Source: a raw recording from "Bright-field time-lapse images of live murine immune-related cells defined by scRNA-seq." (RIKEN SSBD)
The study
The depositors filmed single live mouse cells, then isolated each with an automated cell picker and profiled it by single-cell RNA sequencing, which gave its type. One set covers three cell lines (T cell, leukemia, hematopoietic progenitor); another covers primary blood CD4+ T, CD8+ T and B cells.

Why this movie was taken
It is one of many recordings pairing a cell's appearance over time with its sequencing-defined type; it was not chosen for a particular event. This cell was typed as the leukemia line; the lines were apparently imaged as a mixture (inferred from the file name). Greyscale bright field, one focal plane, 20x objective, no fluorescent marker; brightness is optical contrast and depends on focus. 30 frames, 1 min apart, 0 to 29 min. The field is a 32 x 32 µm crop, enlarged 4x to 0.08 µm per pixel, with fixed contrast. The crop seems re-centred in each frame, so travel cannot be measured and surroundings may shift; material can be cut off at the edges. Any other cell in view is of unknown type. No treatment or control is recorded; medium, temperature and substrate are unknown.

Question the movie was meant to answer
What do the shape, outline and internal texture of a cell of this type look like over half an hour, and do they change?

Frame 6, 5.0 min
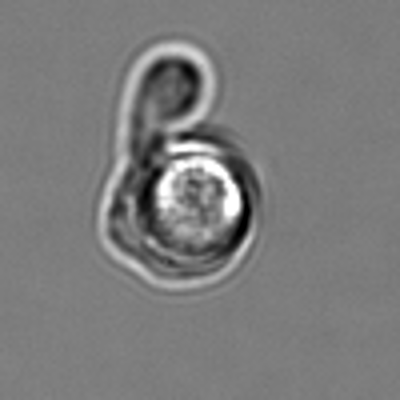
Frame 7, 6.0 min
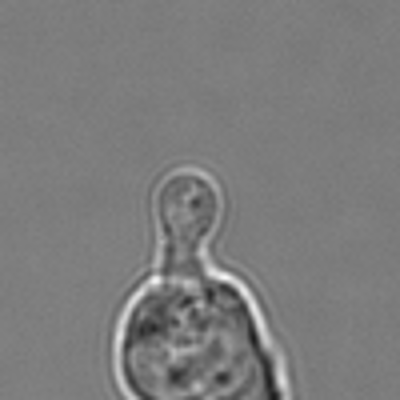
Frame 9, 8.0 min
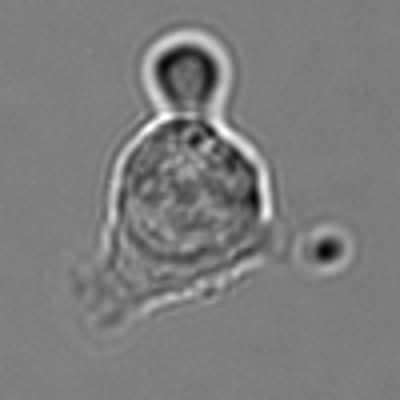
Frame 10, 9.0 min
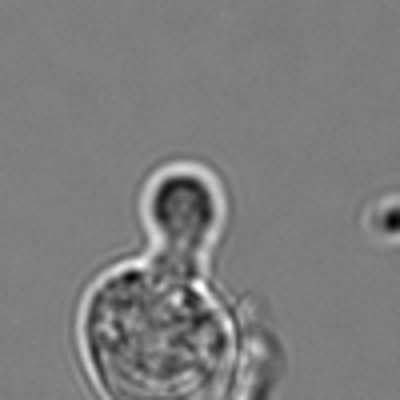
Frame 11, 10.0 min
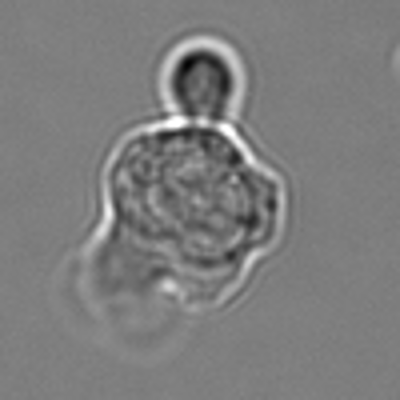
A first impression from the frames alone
In three cases a raised or reoriented body is followed one frame later by the tail coming into focus and a burst of travel. Seen: the body looks domed at 5 min, partly domed at 14 min, and a crosswise spindle with opposite edge contrast at its ends at 24 min. In each next frame (6, 15, 25 min) the knob loses its thick dark rim and shows granules on a straight, open neck, and the knob has moved about 12-13 µm. Inference: the cell may alternate between a raised, contracted or pivoting body with the tail off the focal plane, and a forward lunge that brings the tail to a new height. That would be a three-dimensional stepping gait, not smooth gliding. Exceptions weaken it: the partly bright body at 22 min is not followed by a focused tail at 23 min, and the tail is also sharp at 0, 17, 26 and 28 min.

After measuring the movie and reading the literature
No stepping gait shown; the tail simply trails
One fast-crawling mouse leukemia cell moved with its round tail knob behind in all 27 measured one-minute steps, and the three suspected lunges after a raised-looking body were only average-sized steps.

The cell is a strongly polarised leukemia cell: a large body with changing protrusions and, behind it, a round knob on a neck. The first reader saw three occasions (5, 14, 24 min) when the body looked raised or turned and, one minute later, the knob came into focus and the cell had jumped, and proposed a three-dimensional stepping gait. The deciding test, z-stacks or side views every few seconds, cannot be run on this movie, and the tests that could be run do not support the claim.

The frames are as described, and the distances are right. The empty background carries a weak texture that registers most crops, giving knob steps of 11.6, 12.5 and 12.2 um. But these are not bursts: the median of 27 steps is 10.3 um, and the three rank 11th, 8th and 10th, a result robust to position error. What holds in this one cell is that the knob trails in 27 of 27 steps, over about 280 um.

Brightness does not predict the next step (rho 0.05, p 0.83) or a sharp knob a minute later (rho 0.09, p 0.63). The five brightest bodies are followed by two sharp knobs, chance 0.27. The hand-picked three of three (0.005) omits 2, 15 and 22 min.

Several results lean the other way. Among the nine frames showing the whole cell, brightness tends to precede a sharp knob (p 0.095). Sharp knobs occur only between steps of at least 9.1 um (post hoc p 0.024). In plate14_40 two of the three largest steps follow domed frames. Power is limited: a 1.5-fold lunge would be found in only 45% of trials. A weak link is therefore untested, not excluded.

Three of five other movies have domed bodies; none shows a brightness-to-step correlation, and over four movies 8 of 15 domes precede an above-median step.

The crop may contribute: it is centred on the knob in 21 frames, cutting off the body, and on the whole cell in nine; all seven sharp knobs are in the first group (p 0.07). It cannot itself change focus.

The best explanation is ordinary amoeboid crawling with a uropod-like tail. That the knob is a uropod and brightness is height are inferences; stage drift is disfavoured but not excluded. The record is silent and no paper was found. The nearest opened work describes a roughly 100 s two-phase cycle in T cells in collagen (PMC9090490). Nothing here is established as new.

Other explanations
1. Three-dimensional stepping gait. For: sequences 5-6, 14-15, 24-25; within full-view frames brightness tends to precede a sharp knob (p 0.095). Against: average-sized steps, no lagged correlation, failures after 2, 15 and 22, dome and sharp knob together at 15, full sequence not seen elsewhere. About 6%.
2. Stage focus drift makes the knob sharp. For: single plane. Against: fine background contrast is the same in sharp and other frames (0.79 v 0.81, p 0.92). Not decisive, since the background texture may be camera-fixed. About 6%.
3. Passive rolling or flow. Against: knob trails in 27 of 27 steps while the front protrudes. Rotation about the long axis is not excluded. About 4%.
4. Re-centring artefact as the source of the 11-13 um steps. Rejected by background registration, assuming accurate stage return, which cannot be checked.
5. Sharp knob only during sustained travel. For: all 6 sharp frames with both neighbours measured have both steps >= 9.1 um (p 0.024, uncorrected, found after looking); in plate3_5 the one visibly less blurred knob, at 17 min, follows an 18.4 um step, the largest measured there. Against: step size into a frame does not correlate with knob sharpness (rho 0.13, p 0.52). About 4%; a lead only.

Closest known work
PMC9090490 (opened), nearest: mouse CD8+ T cells in 3D collagen show run-mode shape cycles of about 100 s, front widening with uropod retraction, then forward extension. Same: trailing uropod, fast amoeboid travel, two-phase idea. Differs: 3D data, confining matrix, T cells, no body rising off a plane.
PMC3212573 (opened): Dictyostelium walking, gliding and swimming; cells sometimes attached only at the tail. Differs: organism; walking there is pseudopods becoming side feet.
PMC11520405 (opened): immune cells moving >10 um/min intermittently leave focus in label-free time-lapse. Same: intermittent blur. Differs: treated as a nuisance, in nanowells.
PMC7010256 (abstract only): CLL cells polarise with a uropod, some spontaneously. Differs: human primary cells.
PMC3523968 (abstract only): model of walking by front advance and tail detachment.
Left as new: nothing established.

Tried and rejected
Registration of 0->1 and 13->14 gave no clear peak and was left out. The first brightness measure was contaminated by the halo; the second finds the visible domes at 5, 14, 22 but gives falsely high values in plate3_5, so a halo-free score was run: it ranks the visible domes at the top in main, plate12_9, plate14_40 and plate13_24, though plate3_5 still reads moderately high. Lag -1 gave rho -0.39, p 0.036 (five lags, uncorrected): brightness tends to be lower after sharp knobs; this does not bear on the claimed order but is reported. Whole-cell centroids in the main movie suffer from truncation; knob positions were preferred.

